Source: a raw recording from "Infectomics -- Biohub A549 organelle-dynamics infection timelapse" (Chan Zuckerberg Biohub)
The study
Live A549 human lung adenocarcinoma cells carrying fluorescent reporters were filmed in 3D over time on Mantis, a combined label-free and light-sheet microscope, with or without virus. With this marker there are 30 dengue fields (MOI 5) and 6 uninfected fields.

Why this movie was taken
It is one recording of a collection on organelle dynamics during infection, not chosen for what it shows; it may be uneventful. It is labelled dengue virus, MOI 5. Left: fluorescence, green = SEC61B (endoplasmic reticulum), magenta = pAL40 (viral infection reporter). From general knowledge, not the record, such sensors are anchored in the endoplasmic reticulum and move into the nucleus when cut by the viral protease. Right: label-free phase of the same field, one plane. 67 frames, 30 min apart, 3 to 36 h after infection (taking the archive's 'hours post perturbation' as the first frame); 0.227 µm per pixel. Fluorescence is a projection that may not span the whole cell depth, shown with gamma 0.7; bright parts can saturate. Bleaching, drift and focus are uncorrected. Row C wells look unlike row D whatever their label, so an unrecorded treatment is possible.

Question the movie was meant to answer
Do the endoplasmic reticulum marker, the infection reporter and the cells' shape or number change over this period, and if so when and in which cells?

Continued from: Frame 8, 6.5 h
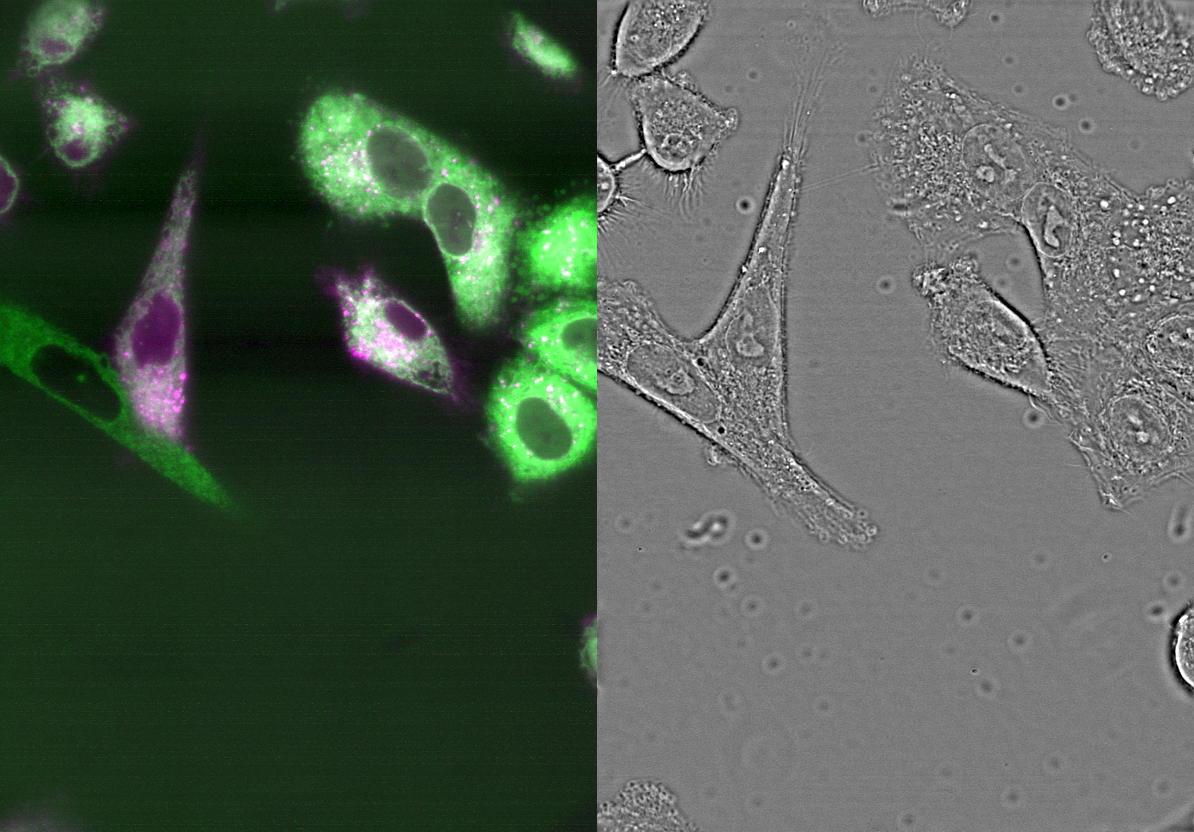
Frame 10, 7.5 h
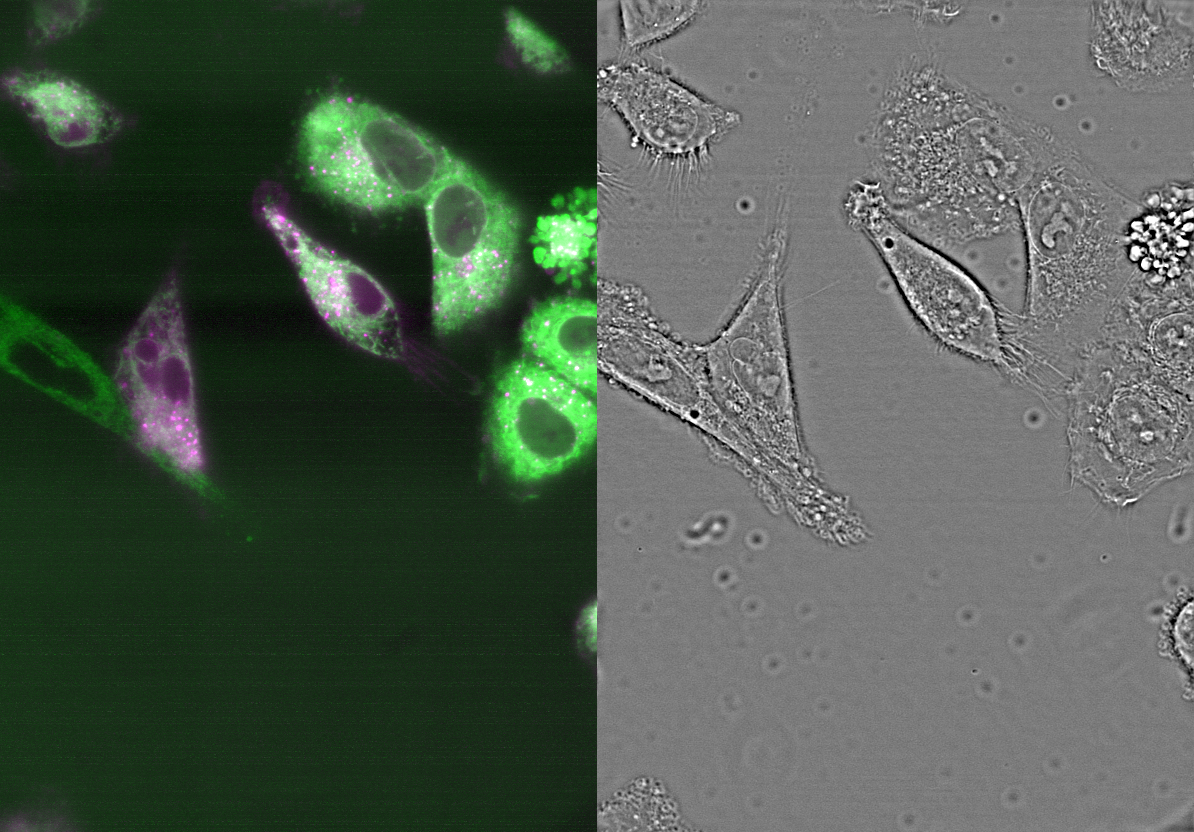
A cell on the cluster's edge has abruptly begun what looks like apoptosis. It was still spread at 7.0 h, but within 30 min it has contracted into a bouquet of blebs. SEC61B fills them and a bright core, so ER has been carried outward, probably as actomyosin contraction detached membrane from cortex. Its nucleus could not be read beforehand, so infection cannot be blamed; phototoxicity or expression stress are alternatives. Its neighbours remain spread and show no clear nuclear reporter gain.

The smaller reporter-rich cell strengthens the polarity-reversal reading: it elongates away from the lower cluster behind a reporter-filled, ER-poor lobe, leaving reporter-containing retraction fibres.

As the elongated cell shortens, its lobed nucleus now appears as two ER-poor ovals with faint reporter, probably lobes joined out of view, although fragmentation is possible. The upper daughter stretches and its bridge is no longer visible, but its sister has left view, so abscission is unproven.

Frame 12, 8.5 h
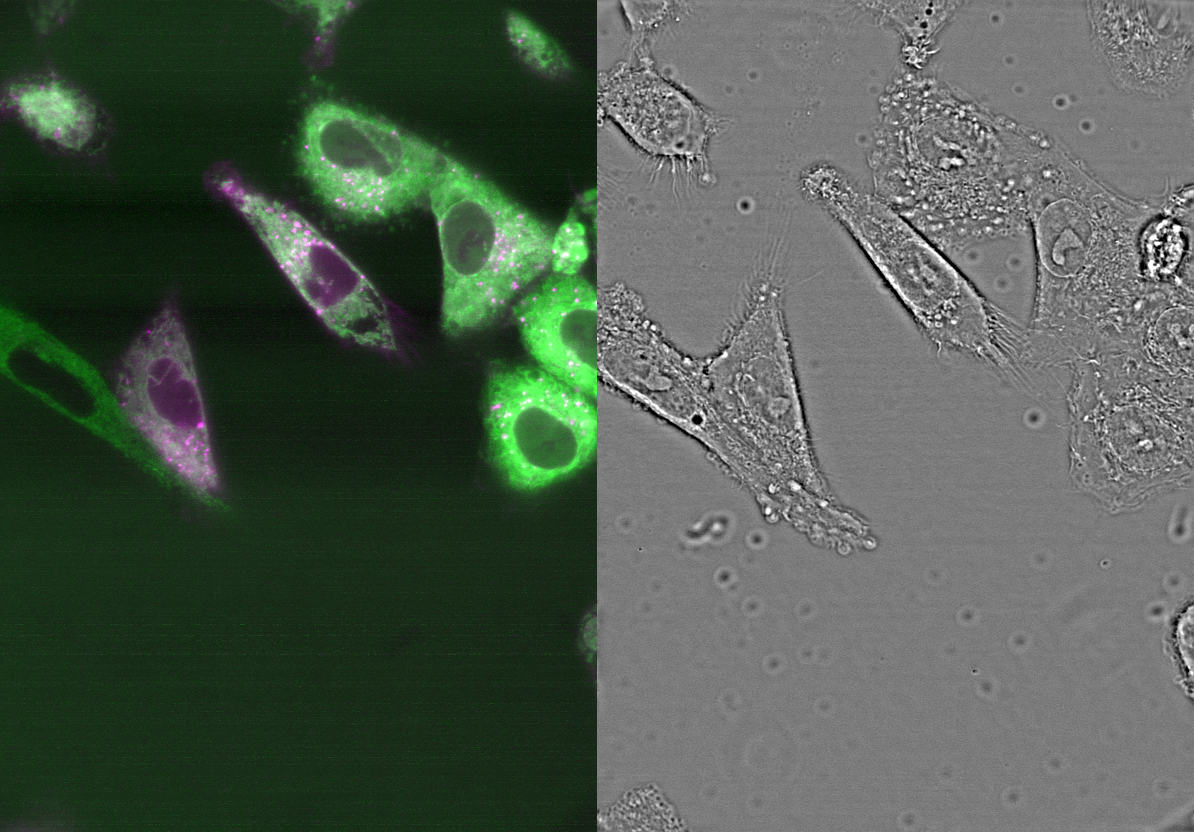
The dying cell is moving from blebbing to compaction, which supports apoptosis. Its bouquet first draws into a bright SEC61B-filled mass, then shrinks by 8.5 h to a small, dense remnant. The neighbouring cluster cell has extended to meet it, so the survivors are probably closing the gap; engulfment is possible but not shown.

In the elongated cell, the two ER-poor ovals now appear as one large nucleus crossed by a thin SEC61B-marked crease. They were therefore probably joined lobes, and my fragmentation alternative looks wrong. A fold in the nuclear envelope would explain the crease as the squeezed nucleus broadens.

The smaller reporter-rich cell keeps advancing behind its ER-poor lobe, while the ER at its rear opens into wider gaps and its nucleus looks broader, with SEC61B strands overlying or indenting it. The upper cluster cell gains bright phase granules, perhaps vesicles or lipid droplets, and its nucleus also shows a fold. Spread cluster nuclei still gain no clear reporter, giving no new evidence of viral cleavage.

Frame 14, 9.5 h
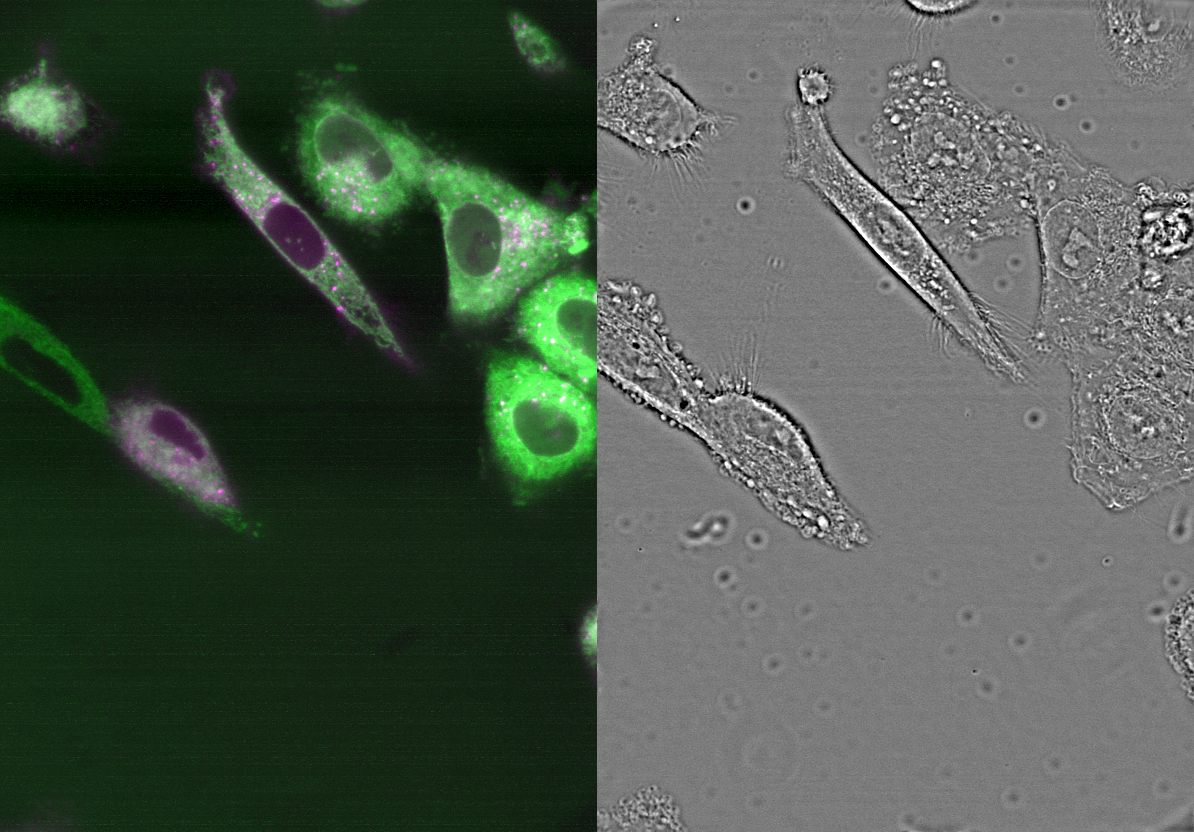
The smaller reporter-rich cell is stretching between an advancing front and an anchored rear. Its leading lobe first rounds into a knob on a narrow neck, then a thin, reporter-containing sheet spreads beside that neck, so protrusion has probably restarted behind a stalled tip. ER fills the lengthening body, and the nucleus moves forward and becomes a smooth oval. A few SEC61B specks remain within its outline, probably envelope infoldings or overlying ER.

The elongated cell continues to contract: it loses its tail, leaves retraction fibres and thickens over the low-reporter cell. Its nucleus narrows and the crease disappears, so that fold was a reversible result of shape or orientation. SEC61B from the low-reporter cell reappears beyond it, suggesting overlap rather than a simple end-on contact.

The apoptotic remnant loosens and loses SEC61B signal, consistent with fragmentation. The upper cluster cell loses its link to the neighbour above. Spread cluster nuclei still show no clear reporter gain.

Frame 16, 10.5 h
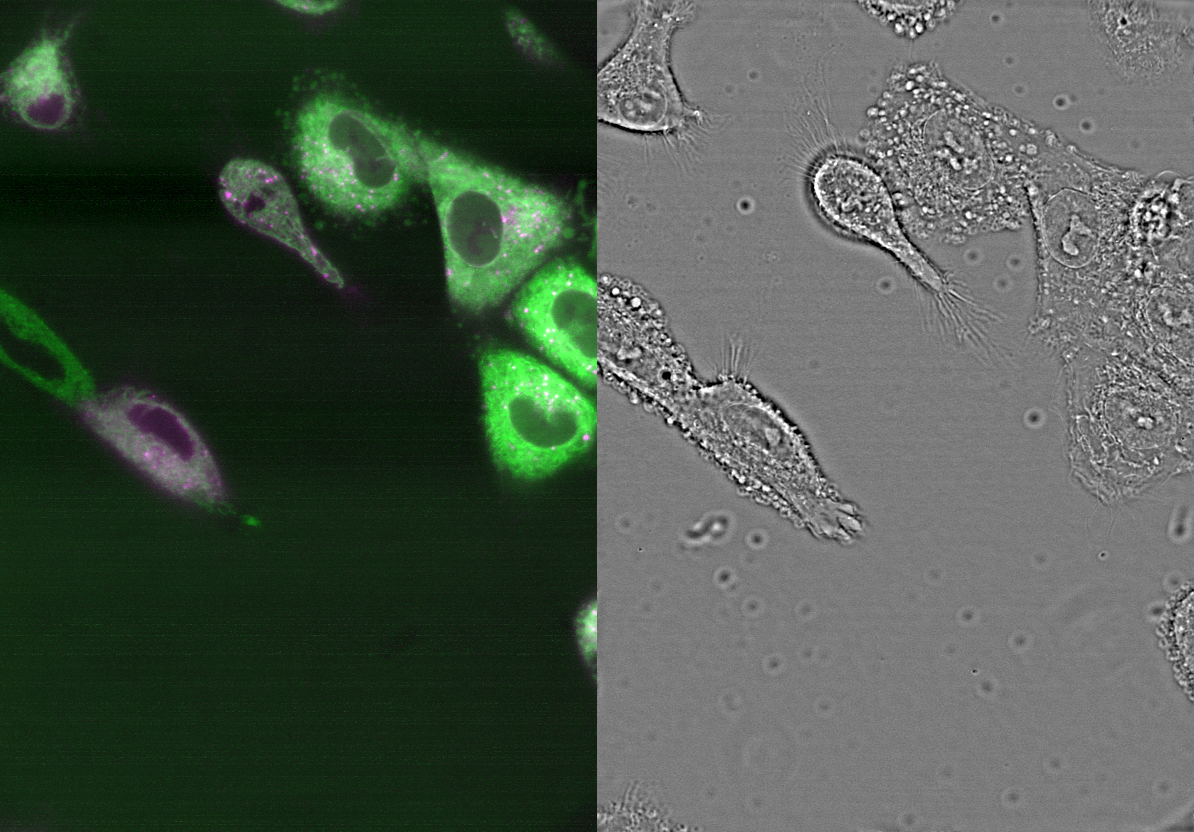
The smaller reporter-rich cell loses its front after a brief success. By 10.0 h its stalled knob is gone and the leading sheet has fanned out, with the nucleus moving up behind it. By 10.5 h that front has collapsed into a rounded head still anchored by a tapering tail, and retraction fibres mark the ground it gave up. The large nucleus is no longer evident: SEC61B-marked ER and reporter puncta spread through the head, and only a small spot is poor in both markers. That is the combination seen where chromosomes lay in the mitosis at 5.5 h, so mitotic entry with envelope breakdown fits best, though thickening could have lifted most of the nucleus out of the projected depth. No chromosome plate is visible, and the lost nuclear pool is not evidence of lost cleavage.

In the cluster, the upper nucleus bends and the lower one's notch deepens around puncta-rich ER, probably under pressure from perinuclear organelles or cytoskeleton. The upper daughter spreads, exposing its reporter-containing nucleus. The apoptotic remnant loses most SEC61B signal but persists in phase. Spread cluster nuclei show no clear reporter gain.

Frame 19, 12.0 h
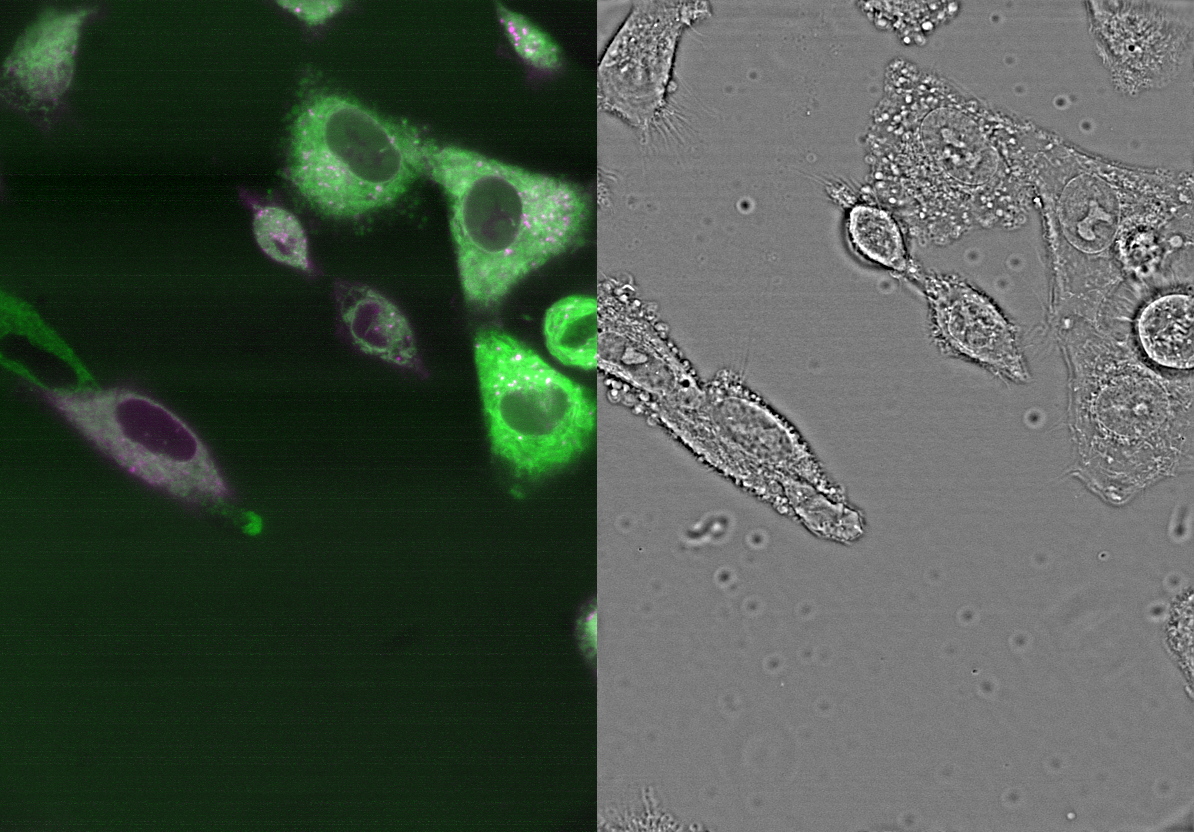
The smaller reporter-rich cell has divided, confirming that its earlier rounding was mitotic entry. It pulls in its tail and becomes a sphere by 11.0 h, its centre poor in both markers, then is two touching daughters by 11.5 h and re-spreads along the division axis by 12.0 h, still joined by a thin bridge. The lower daughter flattens first: its two small ER-poor patches become one larger nucleus with SEC61B strands around and across it, probably as the envelope re-forms. Reporter returns to this nucleus but stays below the cytoplasm, so the refilling restores the mother's pattern rather than showing new cleavage.

A SEC61B-bright cluster cell then rounds away from its neighbours, with SEC61B-marked ER in curved sheets around a cleared centre, probably mitosis. Division thus occurs both in reporter-rich cells and in cells dominated by SEC61B.

The notched nuclei of its neighbours return towards ovals, so those indentations were reversible. The remaining spread nuclei show no clear reporter gain.

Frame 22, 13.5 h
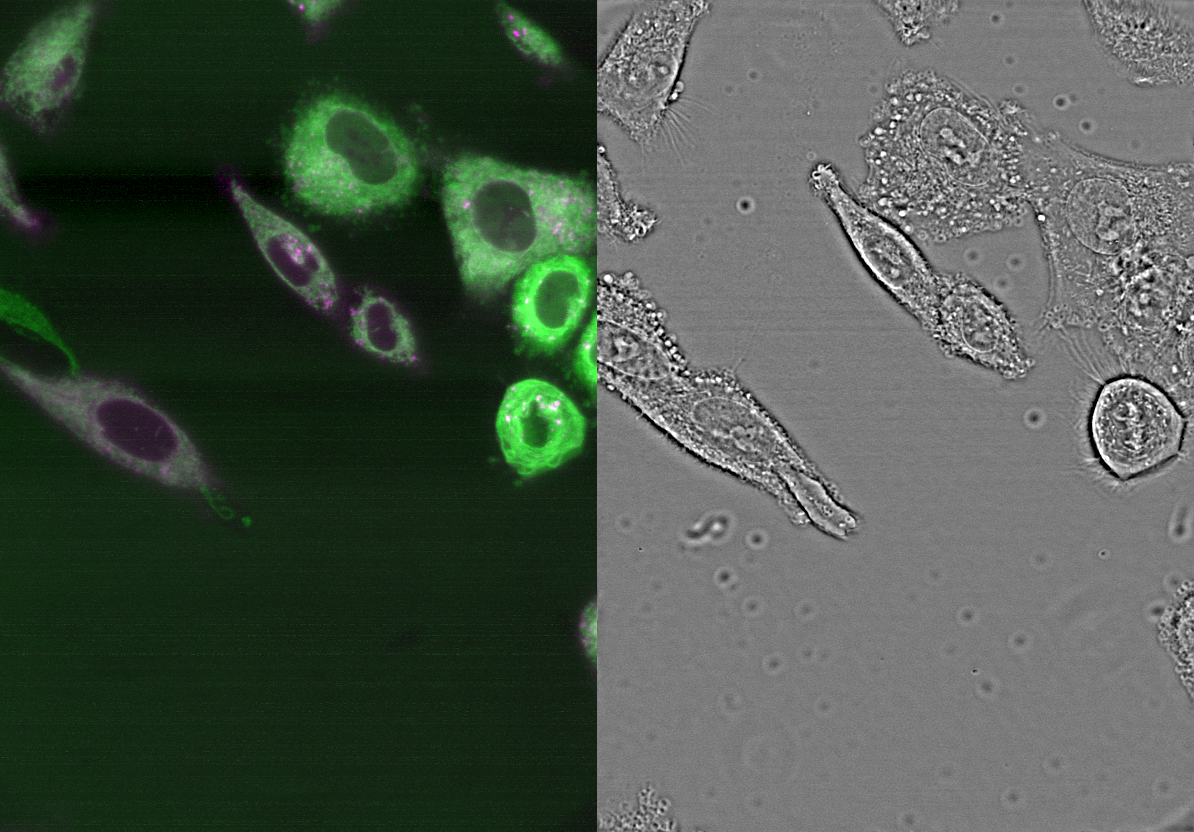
Mitosis continues in the SEC61B-bright cluster cells. The one already rounded has divided by 12.5 h, which confirms the mitosis reading: a compact daughter shows a re-formed nucleus in dense SEC61B-marked ER, with its probable sister at the field edge. Its nucleus gains no clear reporter. The cell below then rounds between 13.0 and 13.5 h, leaving retraction fibres. Its ER becomes concentric sheets around an elongated clearing, where phase shows a granular band, probably a metaphase plate; the clearing is also darker in reporter than this cell's nucleus was 30 min before. Chromosomes thus exclude the faint nuclear pool here as in the reporter-rich cells.

The reporter-rich daughters remain in contact. The upper one elongates quickly by 12.5 h, then its nucleus curves around puncta-rich ER, probably a crowded perinuclear organelle cluster. The lower nucleus also becomes indented.

In the low-reporter cell's tip, the SEC61B-marked mass shrinks to thin loops while the tip persists in phase, so ER has probably withdrawn from a still-attached protrusion. Viral cleavage has no clear new signature, although 8 h, when a similar reporter first moved in dengue-infected cells (PMC9640912), is well past.

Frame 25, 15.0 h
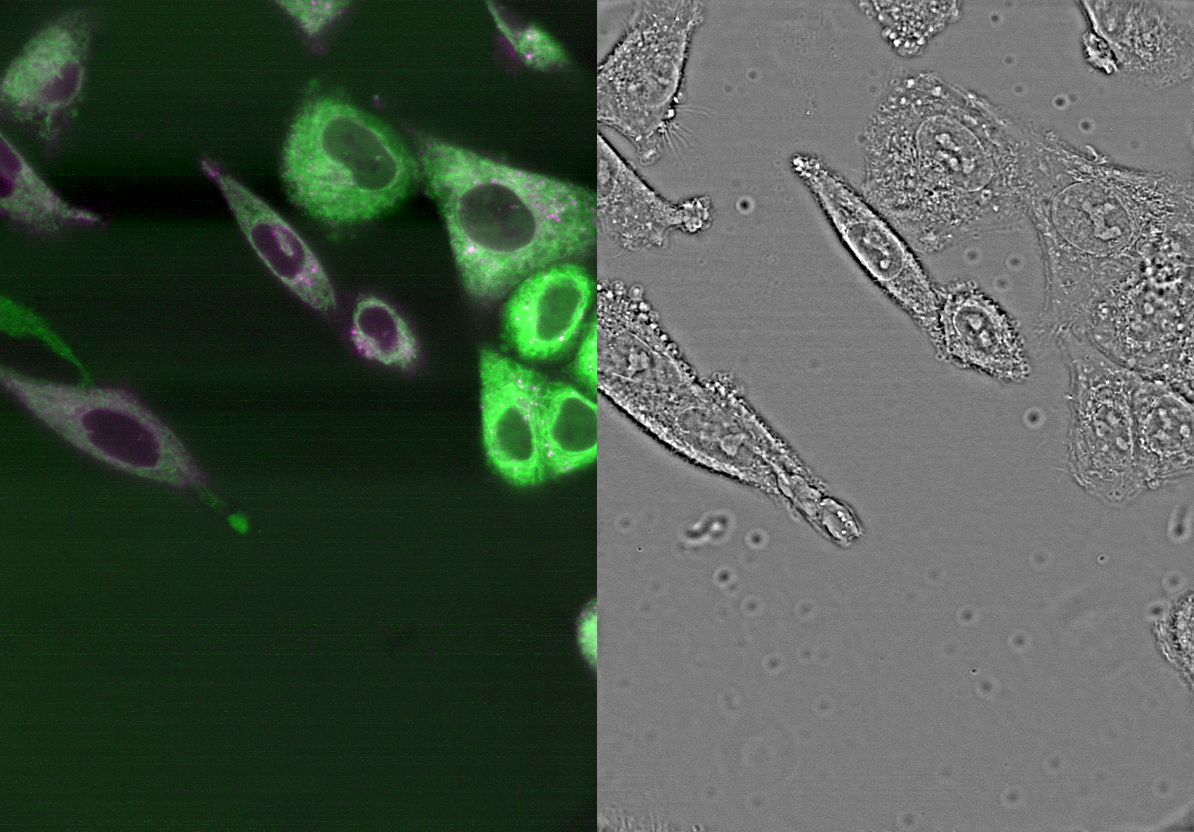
The second cluster mitosis is complete, confirming the metaphase reading. By 14.0 h two daughters lie on either side of the former plate, each with a re-formed, SEC61B-bounded nucleus; ER-filled blebs and strands reach along the old attachment path toward the neighbour above. The left daughter spreads that way by 14.5 h and fills most of the gap by 15.0 h, so retained retraction fibres probably guide re-spreading. The nuclei enlarge while reporter stays below the cytoplasm, so passage through mitosis has not shifted the reporter toward the nucleus and there is no new sign of viral cleavage.

In the upper reporter-rich daughter, the curved nucleus now almost encircles an ER-containing core from 14.0 to 15.0 h, while puncta gather toward its rear. A deep envelope infolding or a ring-shaped nucleus would fit.

In the low-reporter cell's tip, thin ER loops become a compact mass by 14.5 h, so the withdrawal I inferred was incomplete or reversed.

